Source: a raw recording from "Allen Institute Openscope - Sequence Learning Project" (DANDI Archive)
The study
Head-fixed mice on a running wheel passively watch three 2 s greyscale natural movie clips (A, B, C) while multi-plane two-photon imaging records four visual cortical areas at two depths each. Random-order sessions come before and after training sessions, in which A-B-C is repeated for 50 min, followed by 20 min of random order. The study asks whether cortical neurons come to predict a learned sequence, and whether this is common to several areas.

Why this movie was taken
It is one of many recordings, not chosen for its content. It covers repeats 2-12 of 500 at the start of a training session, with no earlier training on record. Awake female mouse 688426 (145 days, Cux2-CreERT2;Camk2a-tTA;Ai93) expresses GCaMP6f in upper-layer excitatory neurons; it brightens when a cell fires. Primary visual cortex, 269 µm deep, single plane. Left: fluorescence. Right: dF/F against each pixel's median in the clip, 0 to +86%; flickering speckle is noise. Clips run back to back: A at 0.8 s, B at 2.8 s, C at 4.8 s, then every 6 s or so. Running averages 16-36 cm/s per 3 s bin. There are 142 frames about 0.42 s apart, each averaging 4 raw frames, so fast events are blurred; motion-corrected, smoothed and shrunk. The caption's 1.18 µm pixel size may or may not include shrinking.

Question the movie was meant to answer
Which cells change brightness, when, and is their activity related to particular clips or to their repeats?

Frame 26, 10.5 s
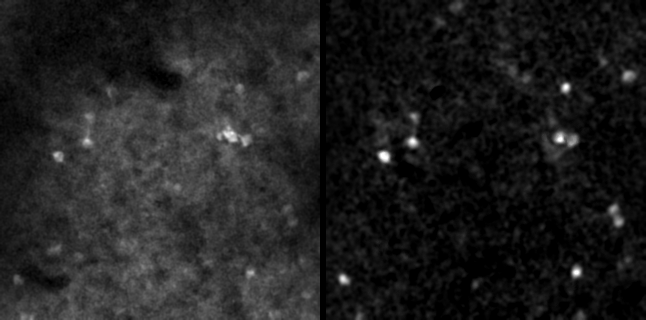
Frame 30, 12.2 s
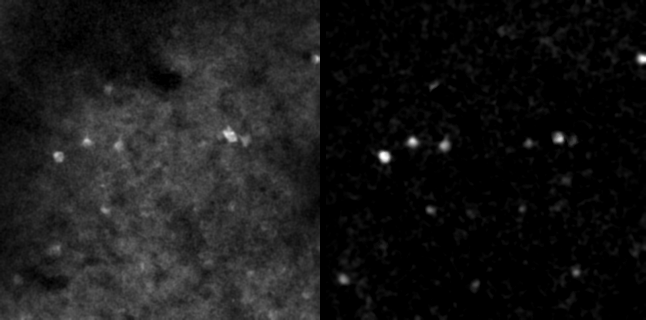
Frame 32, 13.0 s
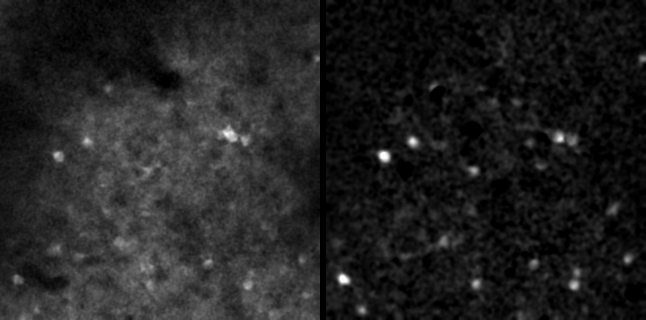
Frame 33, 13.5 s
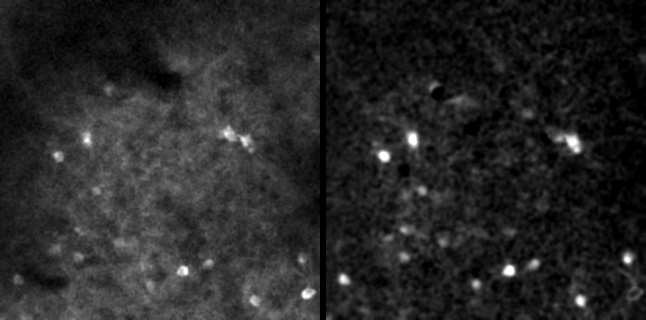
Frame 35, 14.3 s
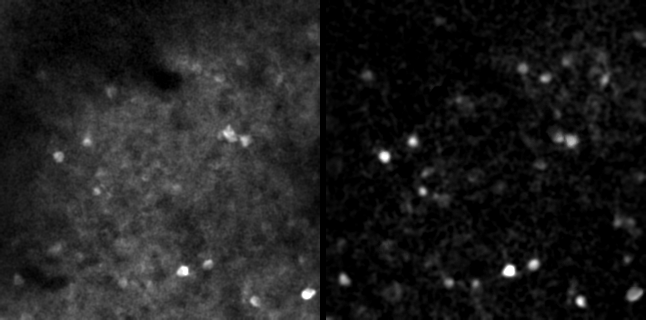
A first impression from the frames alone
The dark soma-sized gaps near 13 s coincide with cells that are bright for much of the later movie, so they may be baseline effects. Seen: two gaps at 13.0-13.5 s lie where the central soma (raised in nearly every shown frame from 35.3 s) and the left soma (from 33.7 s) later sit. The gap near the upper vessel, already present at 10.1 s, lies at the upper-left soma, which is bright in many other frames. Established: dF/F here uses each pixel's median over the whole clip. Inference: a cell bright for about half the clip or more sits below its own median when quiet, and shows as a hole whenever surrounding neuropil rises. Silence could then explain part of what the notes called a depth slip. The crescent rim on the upper-left soma and the bottom-right cell's refocusing still favour some displacement.

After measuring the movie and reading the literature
Dark holes are quiet cells beneath inflated baselines
Three dark, cell-sized holes in the activity map near 13 seconds are not a dimming event: they are cells that were quiet at that moment but bright for more than half the minute, so the map's median baseline was set too high for them, and a brief brightening of the surrounding tissue made them stand out.

First, what could not be tested: without a z-stack or structural channel, axial displacement was not measured, so a small depth change at 13 s is not excluded. The case below rests on three cells in one movie.

The first reader saw three soma-sized dark gaps in the dF/F panel near 13 s and suspected the baseline. That holds. The gaps sit on cells raised in 56, 58 and 65% of frames, and overlap their later bright outlines with IoU 0.82, 0.85 and 0.55. Each pixel's median is then set by the active state, so a quiet cell reads negative and is clipped to black.

Nothing dims at 13 s. Central and left are below their median in all of frames 1-35, and raw brightness of 3 of 3 somata rises at frame 33. The surround changes: that frame has the strongest field-wide rise of the clip. While a cell is quiet, hole visibility follows the surround (r 0.93-0.96), not the soma (r -0.04 to 0.26).

Two tests change only the baseline. With frames 1-31, the central and left holes vanish at frame 33 while upper-left, active in that window, keeps its hole; with frames 76-83, when upper-left was silent, the reverse occurs. With each cell's own quiet frames, 3 of 3 holes vanish (+0.6, +2.1, +5.9% against the ring). The rule also covers other cells: six high-duty cells are abnormally dark in 45 of 45 quiet cell-frames during surges, while 0 of 66 other active cells, 46 of them quiet, is a hole at frame 33. None of five other movies has a comparably active cell or a comparable hole, apart from one faint marginal case, so this is one movie's evidence.

Against this: central and left keep small unexplained residuals at frame 31 (-6.0, -4.0%). Fine structure changes most at frame 33 (z -4.4), falling to -1.8 only after wide masking of active cells; that test would catch a 20% blend with another session's image (z -6.9) but not a 10% one. One neighbour shifts 1.7 px in frame 34. The upper-left crescent is better read as an overlapping second source, by inference.

The principle is known: tonically active neurons have raised baselines and go negative when quiet (PMC7815594). The panel was made for this scan, so this says nothing about the authors' analysis. Dark spots in it should not by themselves be taken as inhibition or motion. Why these cells are so active, and what drives the surge, is untested.

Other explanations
AXIAL (DEPTH) SLIP AS CAUSE OF THE HOLES, about 3%. Test needed: z-registration; not possible. Indirect tests: raw somata brighten at frame 33 in 3 of 3; local in-plane shift around each cell is at most 0.05 px in frames 31-34, whole field at most 0.15 px at 33-34; hole depth depends on the baseline window. Against my reading: block similarity of fine structure has its lowest value of the clip at frame 33 (z -4.4; -4.1 with an 8-px mask). It falls to z -1.8 only once active cells and filter halos are masked by 14 px, which also leaves fewer pixels. Sensitivity of that masked test: a 20% blend of another session's image of this field gives z -6.9, 10% gives -3.5, 0.5 px lateral gives -5.1; the movie's own minimum is -3.4, so a slip equal to a 10% blend or less is not excluded.

UPPER-LEFT CRESCENT AS DISPLACEMENT OF THAT CELL, about 15%; an overlapping second source is preferred (inference, 1 cell). Components peak at (107,88) and (109,93), 5.4 px apart, though that fit was contaminated by another cell. Fitted crescent weight varies separately (r -0.40), high in frames 27-33, 47-49 and 54-64, near zero in 76-84. Neighbour (57,155) stays within about 0.3 px in frames 24-36; neighbour (86,140) does too except frame 34, when it shifts 1.7 px, with an overlapping source likely but unproved.

ACTIVE INHIBITION OF THE THREE CELLS AT 13 s, about 1%: 3 of 3 raw traces rise.

BOTTOM-RIGHT 'REFOCUSING': the cell appears by frame 34 with a stable centroid afterwards; onset of activity suffices, not proved.

LEFT-EDGE STRIP: no dip below 0.85 of median in the raw panel; no evidence of motion.

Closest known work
NEAREST: PMC7815594 (Calcium Imaging and the Curse of Negativity; opened at matching passages). Same: tonically active cells, V1 included, have an elevated baseline, so a fall in firing appears as a negative deviation that non-negative processing discards; moving baselines create artefacts. Differs: traces and simulations, mainly zebrafish, about real inhibition; no hole in a pixelwise map revealed by a neuropil surge. What is left as new: only this worked example, no new biology or principle.

PMC8032960 (opened at passages). Same: the choice of F0 changes the interpretation of activity. Differs: initial-window, sliding 8th-percentile and minimal-variance F0; no per-pixel median.

PMC7318612 (opened at passages). The rival mechanism: axial motion during running in mouse V1 lowers or raises ROI fluorescence, displacements up to about 5 µm common. Differs: corrected with a reference volume, not available here.

PMC10192216 (opened at passages). Another Allen OpenScope dataset; neuropil subtraction and a 180 s sliding baseline. No discussion of holes in the passages read.

PMC5823956 (FISSA; abstract only). Neuropil contamination of soma signals.

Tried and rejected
In my first draft I said the residual at frames 31-32 is expected where a soma is dimmer than its surround. Withdrawn: quiet somata are as bright as or brighter than the ring (ratios 1.01, 1.15, 1.40). Most of the residual goes when the baseline comes from quiet frames only.

A dark-spot count from the five lowest frames per pixel was not useful and went against me as run: 24 spots with the median baseline (8 near high-duty cells), 29 with the 15th percentile, probably because filter halos around bright cells count as dark (inference). An absolute-threshold count gave zero holes with the 15th percentile, nearly true by construction, so contrast against quiet sites was used.

A structural step at frame 33 looked like a depth slip until halos were masked. Projection on the plane-difference axis from another session was within noise. NMF at upper-left was contaminated by a neighbour, so a two-template fit was added. Same-mouse sessions register to this field (r 0.79, 0.74) but give no z-stack.

Processing check: the holes come from the per-pixel median and the clip at 0%. Extra smoothing does not make them: at frame 33 they are deepest with none added (-15.6, -9.1, -8.3%) and shallower with 3 px (-10.1, -2.1, -4.3%). Averaging 4 raw frames could blur fast motion, but cannot explain central and left staying low for 35 frames (inference).

